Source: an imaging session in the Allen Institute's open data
# The neuron that earned the water fired after it arrived

One neuron in a mouse's motor cortex was given control of a water port. When the cell was active, the port slid towards the mouth. The mouse collected 92 rewards in 102 completed trials, which looks like mastery. Yet the cell began the session firing hardest about a second after the water came, when its activity could no longer help. Some twelve minutes in, that late burst disappeared, and a group of neighbouring cells grew more active as the mouse licked. The new pattern lasted about three minutes. Then the task was made harder, the image kept fading, and the pattern dissolved.

The session shows a cortical circuit organised around collecting the reward, and a controlling cell whose timing changed without its output growing. All of it comes from one mouse on one day.

## The circuit and the task

Layer 2/3 of motor cortex combines sensory and other long-range input with local recurrent activity, and feeds the deeper layers that send commands out. A brain–computer interface lets the experimenter decide which of its cells matters. In published work on this task, that "conditioned neuron" is chosen to be active but little driven by the start of a trial. Mice raise its activity within tens of trials, in the last second before reward and lingering after it, while most neighbours change little. Local connections change too (Daie and colleagues, bioRxiv 2026, PMC12991118).

Here, two-photon calcium imaging followed 238 cells in primary motor cortex, 112 µm deep, near the top of layer 2/3. The mouse was an eight-month-old female from a Cas9-expressing line. The records name neither the calcium indicator nor any gene edit, so the cell types are unknown, as is her earlier training. The task ran for 18.5 minutes, after 72 seconds of imaging at rest.

Each trial began with the port withdrawing and a tone sounding. The neuron then had 10 seconds to bring the port about 6 mm closer, in 13 steps. Fluorescence above a fixed threshold produced steps, faster when the cell was brighter. A lick at the arrived port released water, and the next trial waited until the neuron had quietened. The experimenter changed the gain, meaning the port speed obtained from a given signal, five times.

Activity below is given as the percentage by which a cell's fluorescence exceeded its own slowly changing baseline. Licking also shifted the tissue, probably in depth, brightening some cells and dimming others whether or not they fired. The conditioned neuron was among the most affected, gaining an estimated 45% in brightness.

## The conditioned neuron began as a follower of reward

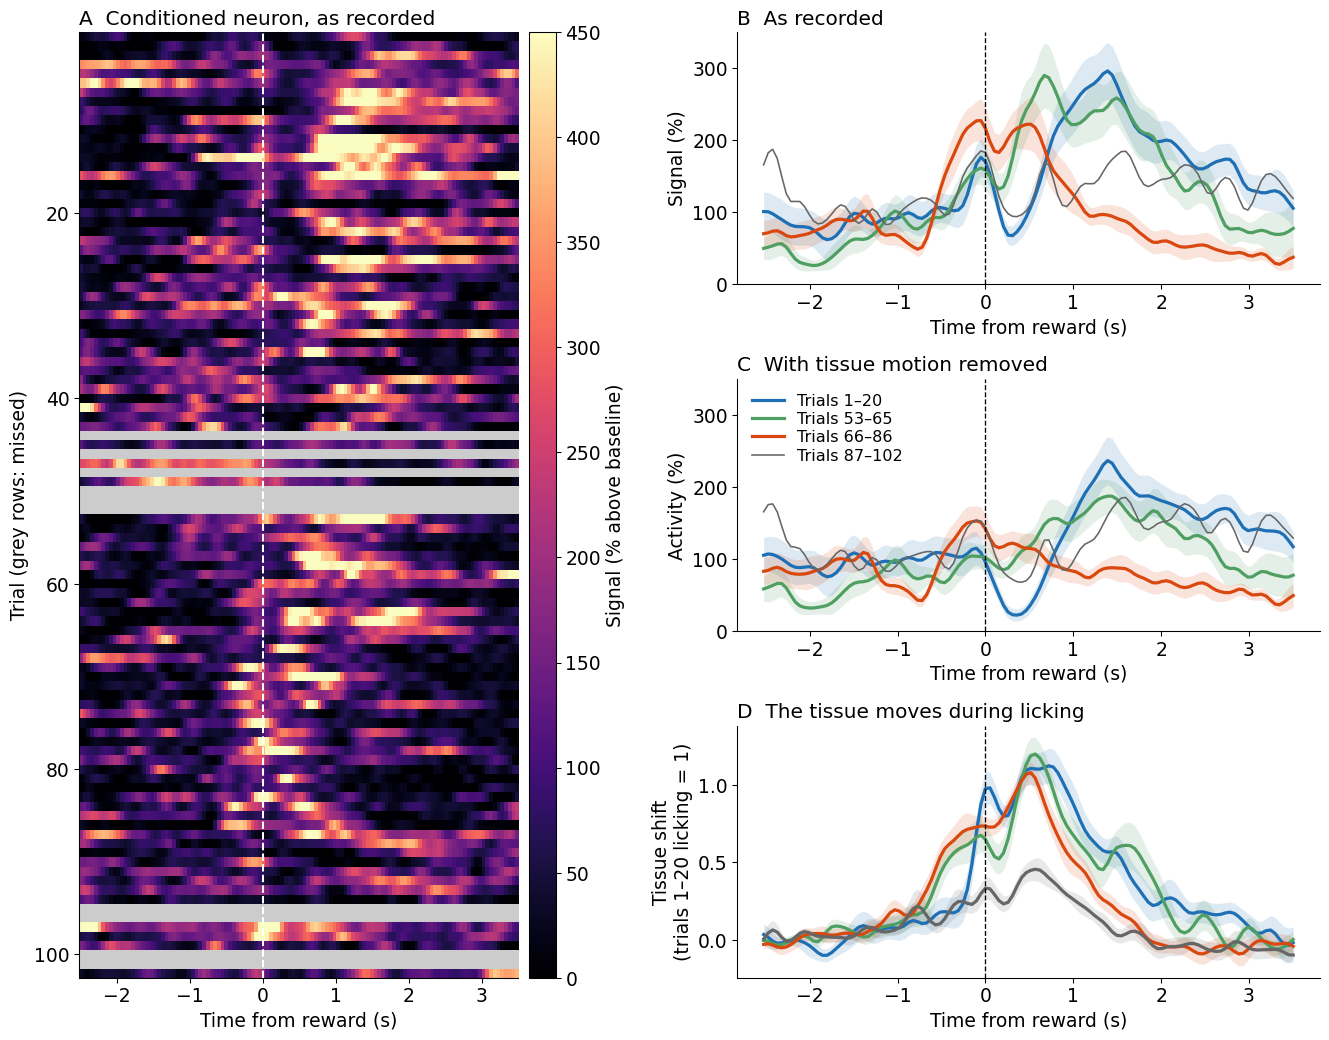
In the first 20 trials the neuron averaged 81% above baseline while it was driving the port. From 0.75 to 2.5 seconds after the reward it averaged 230%. The later period was the more active on 17 of those 20 trials. The burst peaked a median 1.2 seconds after the water, which is also when a typical bout of licking ended. Over the whole session, no other cell in the field rose as much between one and two seconds after reward.

The burst survives removal of tissue motion, at 182% against 90% (panel C). The smaller peak at the moment of reward largely does not. Beneath it, the cell appears to pause as drinking begins, dropping to about 30% before it fires.

Little of the neuron's output moved the port. The periods in which it could do so made up 29% of the time in those early trials but held only 13% of its above-threshold signal. The rules create much of that imbalance, since a trial starts only after the cell has gone quiet and ends sooner when it is active. The same signal played backwards gives 25% and 13%. The cell's activity also delayed the next trial: the mouse sat a median 6.5 seconds between reward and the next tone, about twice the shortest possible wait.

The rules alone do not produce so large a burst after the water. It was present within the first few trials and grew over the first dozen, so it probably builds on input the cell already had, perhaps related to swallowing or a shift of posture.

## The late burst vanished for three minutes

In trials 66–86, the cell's median peak lay at the moment of reward instead of 1.2 seconds after it. The clearest comparison is with trials 53–65, which had the same gain (panel B above). Between the two stretches, the cell's mean fluorescence stayed the same to within 1%. Its signal after the reward fell from 207% to 87%, while that in the half second before reward rose from 140% to 211%.

Only the first of these changes is secure. With tissue motion removed, late activity still halved, from 157% to 76%. The stretch was picked out by eye, but shuffled trial orders rarely produce so deep a drop anywhere (p = 0.001). The peak around reward, by contrast, was mostly the cell moving into focus. It shrank from 124 to 43 percentage points above the level during the approach, and the rise before reward was within chance (p = 0.19). The neuron lost its late burst, with only weak evidence that it gained an early one.

The mouse did better as this happened. The port arrived in a median 4.6 seconds instead of 6.1, the wait for the next trial shortened by a second, and rewards rose from 5.3 to 6.9 per minute. The share of the cell's signal that fell within the useful period rose from 23% to 44%. About three quarters of the time saved on the approach was in the first ten steps, which depended on the cell's background activity. Its average while driving the port rose from 55% to 84%.

Around trial 87 the gain was cut from 82% to 58% of its starting value. Late activity returned in a diffuse form, and the median peak went back to 1.4 seconds after reward. The slide may have started a few trials before the cut, so the cut is not a proven cause.

One guess is that reinforcement weakened a burst that only postponed the next reward. Another is that the mouse dropped a habitual movement after drinking and the cell followed. The tissue did settle sooner in the good stretch, with less than half the earlier displacement in the late period (panel D), although late activity afterwards returned without it.

## High success required no increase in output

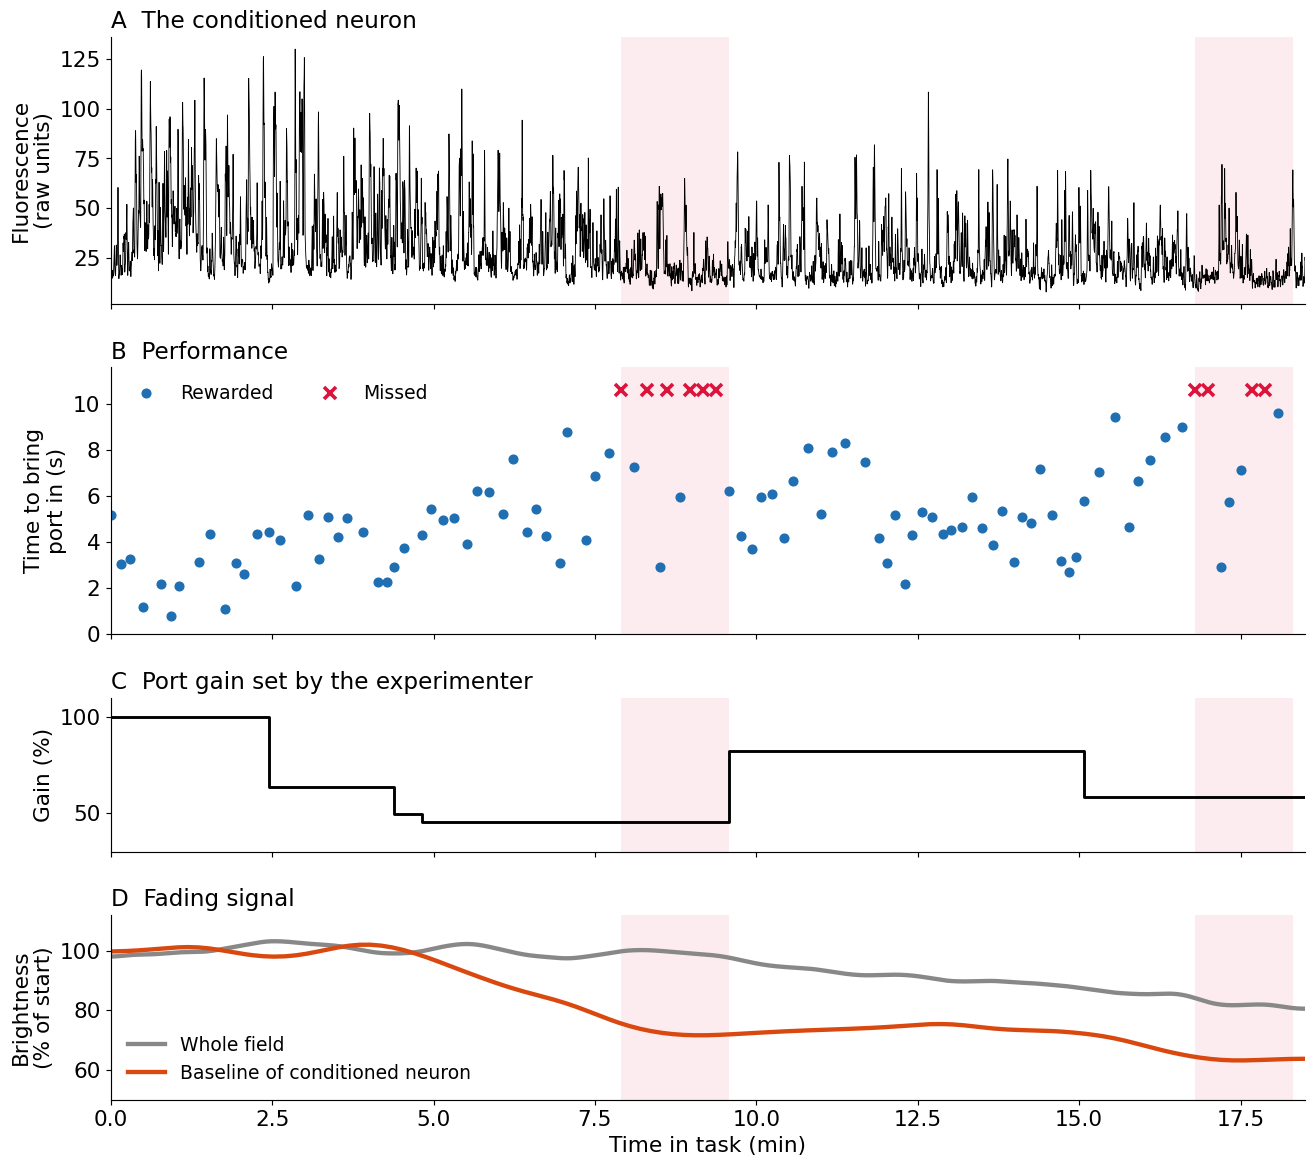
The mouse succeeded on each of the first 43 trials, even as the gain was lowered to 46% of its starting value. The neuron did not need to change for this. A model of the port, fed the cell's recorded signal, reproduces the outcome of 101 of 102 trials and the arrival times to a median 0.2 seconds. Fed the cell's activity at rest, before any trial, it succeeds every time at the starting gain, in a median 3.3 seconds. The real mouse took 3.2 seconds in her first 20 trials. Even at the lowest gain, resting activity succeeds 97% of the time, or 90% after allowing for the brighter image at rest.

The threshold was low enough that the resting signal exceeded it 59% of the time, and flicker in the measurement crossed it too. At the starting gain, even the quietest fifth of the early recording, mostly noise, brings the port in after about 5.4 seconds.

Nor did later activity drive the port better than early activity. Judged at the starting gain, and with the dimming of the field undone, trials 1–20 would have taken 3.2 seconds, trials 21–43 would have taken 3.4, and the good stretch of trials 66–86 would have taken 3.7. Undoing the cell's own, deeper dimming brings that stretch to 3.0 seconds, still no reliable improvement.

One measure does resemble the published result. Over the first 40 trials, the neuron's activity in the last second before reward grew faster, relative to its baseline, than that of almost every other cell. But its baseline was sinking, and its raw fluorescence in that second rose only 10%, within chance. A lower gain also makes it more likely that a trial ends on a large event. The evidence for a learned increase is thus weak. A likely reason is that so easy a threshold left the mouse no early errors to learn from.

## The misses came when the cell had dimmed

All ten misses fell in two runs, shaded in the figure above, both at low gain. In each miss the port completed 8 to 12 of its 13 steps. Restoring the cell's baseline to its starting brightness rescues all ten in the port model, but the dimming seems to have had two sources.

During the first run, six misses in trials 44–52, the field was still at 99% of its starting brightness. The conditioned neuron's baseline, however, had fallen to 73%. The tissue seems to have drifted in depth, because some structures had brightened while others dimmed, and that pattern was at its most extreme here. The cell was also less active. It spent 20% of the time above twice its quiet level, against 42–53% earlier. The misses ended when the gain was raised, and the focus partly recovered at about the same time.

During the second run, four misses in trials 95–102, the whole field had faded to 82% and the neuron's baseline to 63%. The experimenter's note blamed this final collapse on bleaching, and undoing the field's fade in the model rescues all four trials. Fading was not sufficient, though. The activity of trials 66–86, dimmed to match and run at the final gain, still succeeds on 20 of 21 trials. The cell had to become quieter as well.

The interface compares raw light with a fixed threshold, so it treats a dimmer cell as a less active one. For this particular neuron a second trap is plausible. Much of its activity followed reward, so each miss removed one of the events that excited it.

## The neighbours were organised around collecting the water

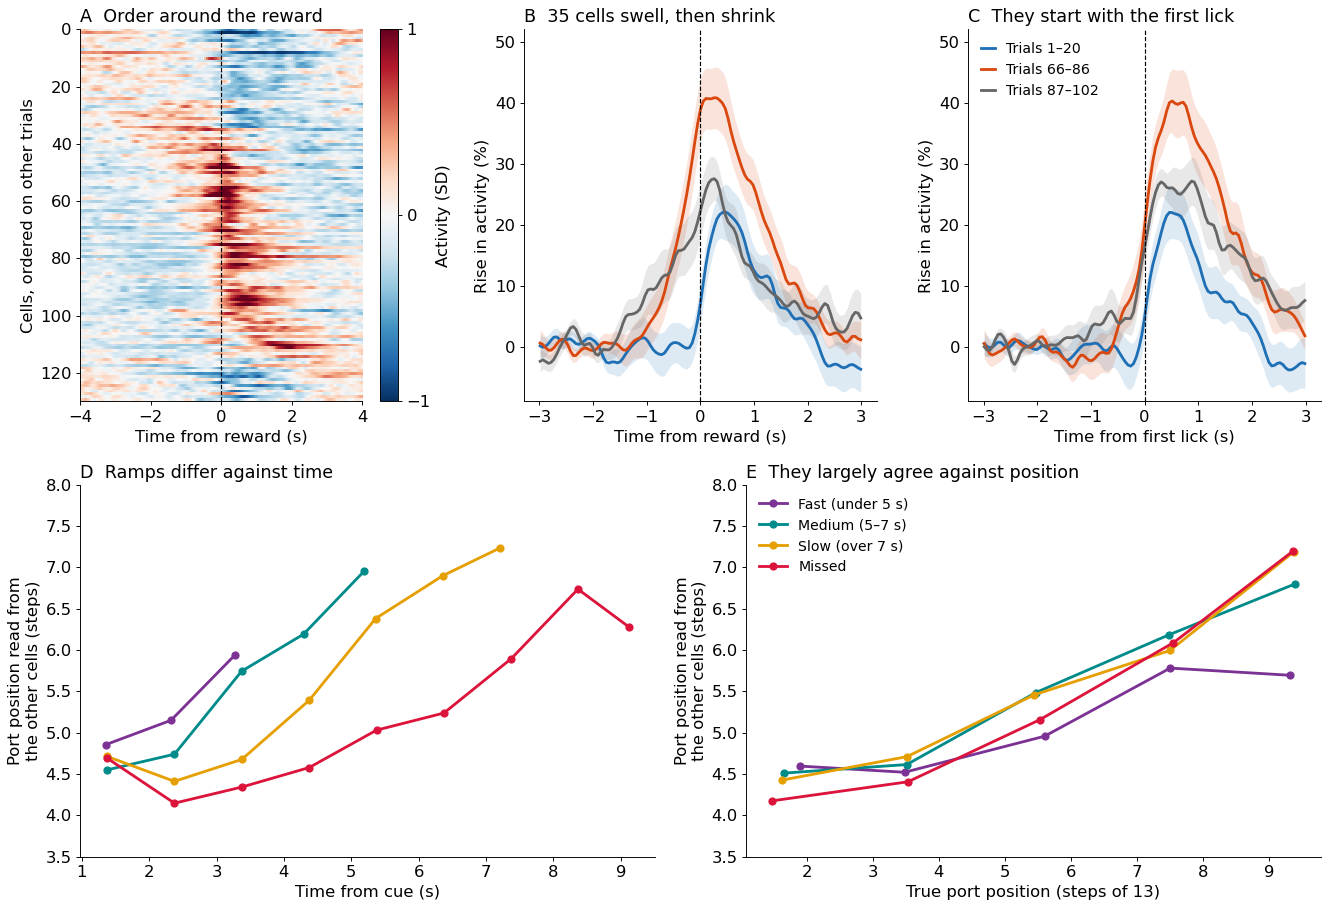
The tone had little hold on individual cells. Ten of the 238 rose reliably and three fell. At reward, about 44 cells (18%) rose and 22 (9%) fell, where chance would give two or three in all. These counts keep only responses seen both with and without an allowance for tissue motion, and a stricter allowance leaves 32 and 10. With none, the reward counts were 91 and 75, so more than half of the apparent responses could be motion.

With motion removed, about half the cells, 130, had a time course around reward that repeated across separate sets of trials (panel A). Of these, 41 were most active during the approach, 67 peaked between a quarter second before the water and one second after, and 22 peaked later. The middle cells were sharply timed, their peaks typically repeating to within 0.1 seconds. The others were loosely timed, and most were marked more by a dip than by a peak.

That middle phase changed along with the conditioned neuron (panel B). A group of 35 reward-time cells, identified on other trials, rose by 18% in the second after reward in trials 1–20, with motion removed. The rise was 36% in trials 66–86 and 21% in the final trials. The surrounding mesh of axons and dendrites changed by 2% or less. This swell clearly exceeded what shuffled trial orders produce (p = 0.001). The mouse licked seven to eight times in that second throughout, so lick number there does not explain it.

The group's onset followed the tongue. It reached half its peak at about the moment of reward at first, and 0.3 to 0.5 seconds before it in later trials. But measured from the first lick, it did so within about 0.1 seconds in every period (panel C). What had changed was that the mouse touched the port before it had fully arrived, on 4 of the first 20 trials, 11 of trials 53–65 and 17 of the 21 in the good stretch. A slower port gives more chance to do so. Trials with more of these early licks had larger group responses (rank correlation 0.36).

These cells probably report movement more than water. Three times, about six minutes apart, a surge lasting six or seven seconds swept the field with only a few licks, perhaps during grooming or struggling. The group was then as active as at its best rewards, while the conditioned neuron stayed below its session average. Movement signals are known to be widespread in the mouse brain and especially strong in motor regions (Nature Neuroscience 2025, PMC12779545).

Within a given period, a large group response did not predict earlier activity in the conditioned neuron on the same trial (rank correlation near zero). The two may share a slow change of state or strategy, with no sign that one drove the other.

## The circuit tracked the approaching port

Trials lasted from about one to ten seconds, which partly separates the passage of time from the progress of the port. The other cells followed progress (panels D and E above). Their combined activity predicted the port's position on unseen trials with a correlation of 0.52, using only moments at least half a second before the first lick or the port's arrival. Roughly 27 cells rose as the port came nearer, and a similar number fell.

With elapsed time held constant, the link to position remained (0.38). The population ramp was steeper on quicker trials and shallowest on missed ones, where it climbed although no water followed. Accounting for tissue motion and for the conditioned neuron's own activity left most of it intact (0.33). The cells carried some information about time as well: a readout built for elapsed time reached 0.31 with position held constant.

The signal is coarse and widely shared, since the surrounding axons and dendrites predicted position about as well (0.49). In the published version of the task, a pole on the port lets the whiskers sense its distance, so touch is a possible source. Growing readiness to lick, or a gradual change of posture, would look much the same.

## Two cells marked opposite halves of the trial

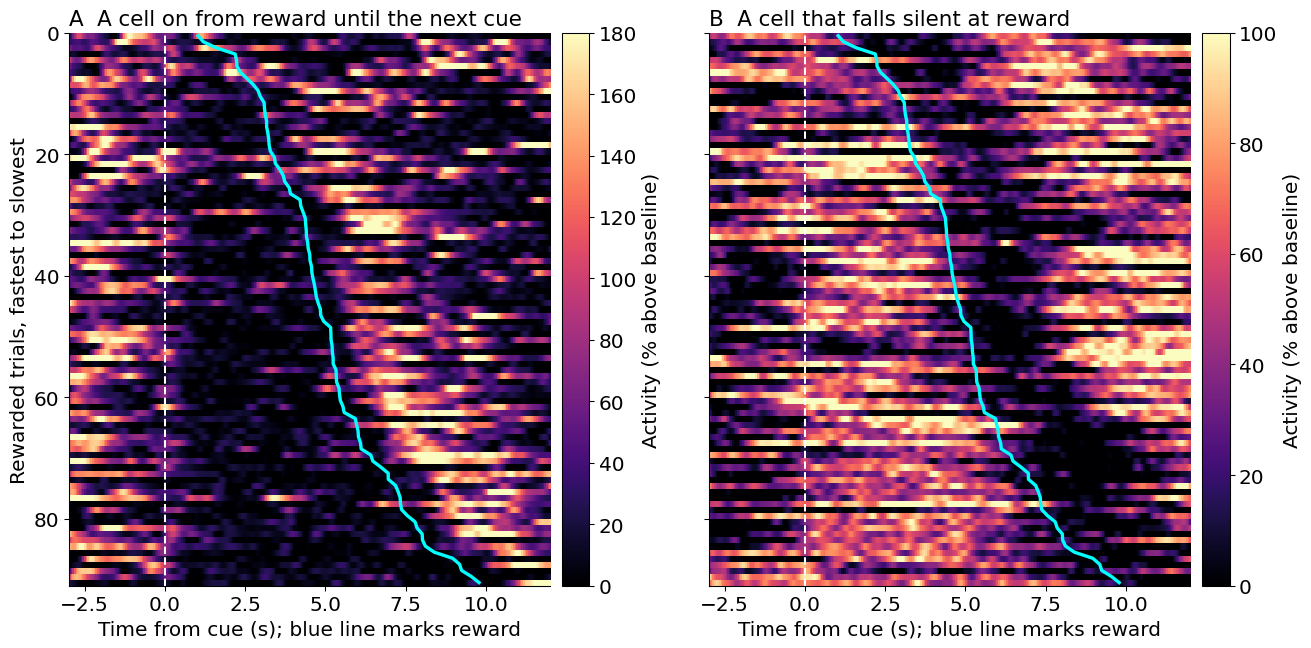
One cell was nearly silent at rest and during the approach, then switched on after the water. It went from 16% to 84% above baseline, rising on 73 of 92 rewards and peaking at 1.8 seconds, after licking had usually stopped. It then stayed active until the next trial began. Five to six seconds after a reward it stood at 60% if the next trial had not yet started and at 10% if it had. The tone, or the port's withdrawal, appears to switch it off. Only two of the ten misses were followed by a comparable rise.

This cell's response also changed over the session, from a rise of 28 percentage points in the first trials to 99 in the good stretch and 37 at the end. It had nearly reached that height by trials 53–65, well before the conditioned neuron lost its late burst.

A second cell did roughly the opposite. It held a plateau near 47% through the approach, however long that took, and sank to 3% after the reward, falling on 81 of 92 trials. Its decline began before the water came, and it recovered after three to four seconds. This pause stayed about the same size all session, so the changes in other cells were not a uniform rescaling of the field.

Neither cell followed tissue motion, and their surroundings showed little of either pattern. Together they distinguish waiting for water from having had it, over several seconds. They might hold a memory of task state through recurrent input, or follow two postures that the mouse alternated between. Their moment-to-moment correlation was weak (−0.17), which gives little reason to think that one inhibits the other.

## What the session adds

In this mouse, upper motor cortex followed the port's approach, responded most strongly as the water was collected, and marked the pause that came after. The conditioned neuron began in the last of those phases and for a few minutes withdrew from it. Its total output never measurably improved on where it started. Whether the change came from local synapses or from a changed movement remains open, since neither connections nor body movements were measured here. The session does show that a 90% success rate can conceal a cell that fires hardest when it cannot help, and that its timing can change while its mean activity stays the same.

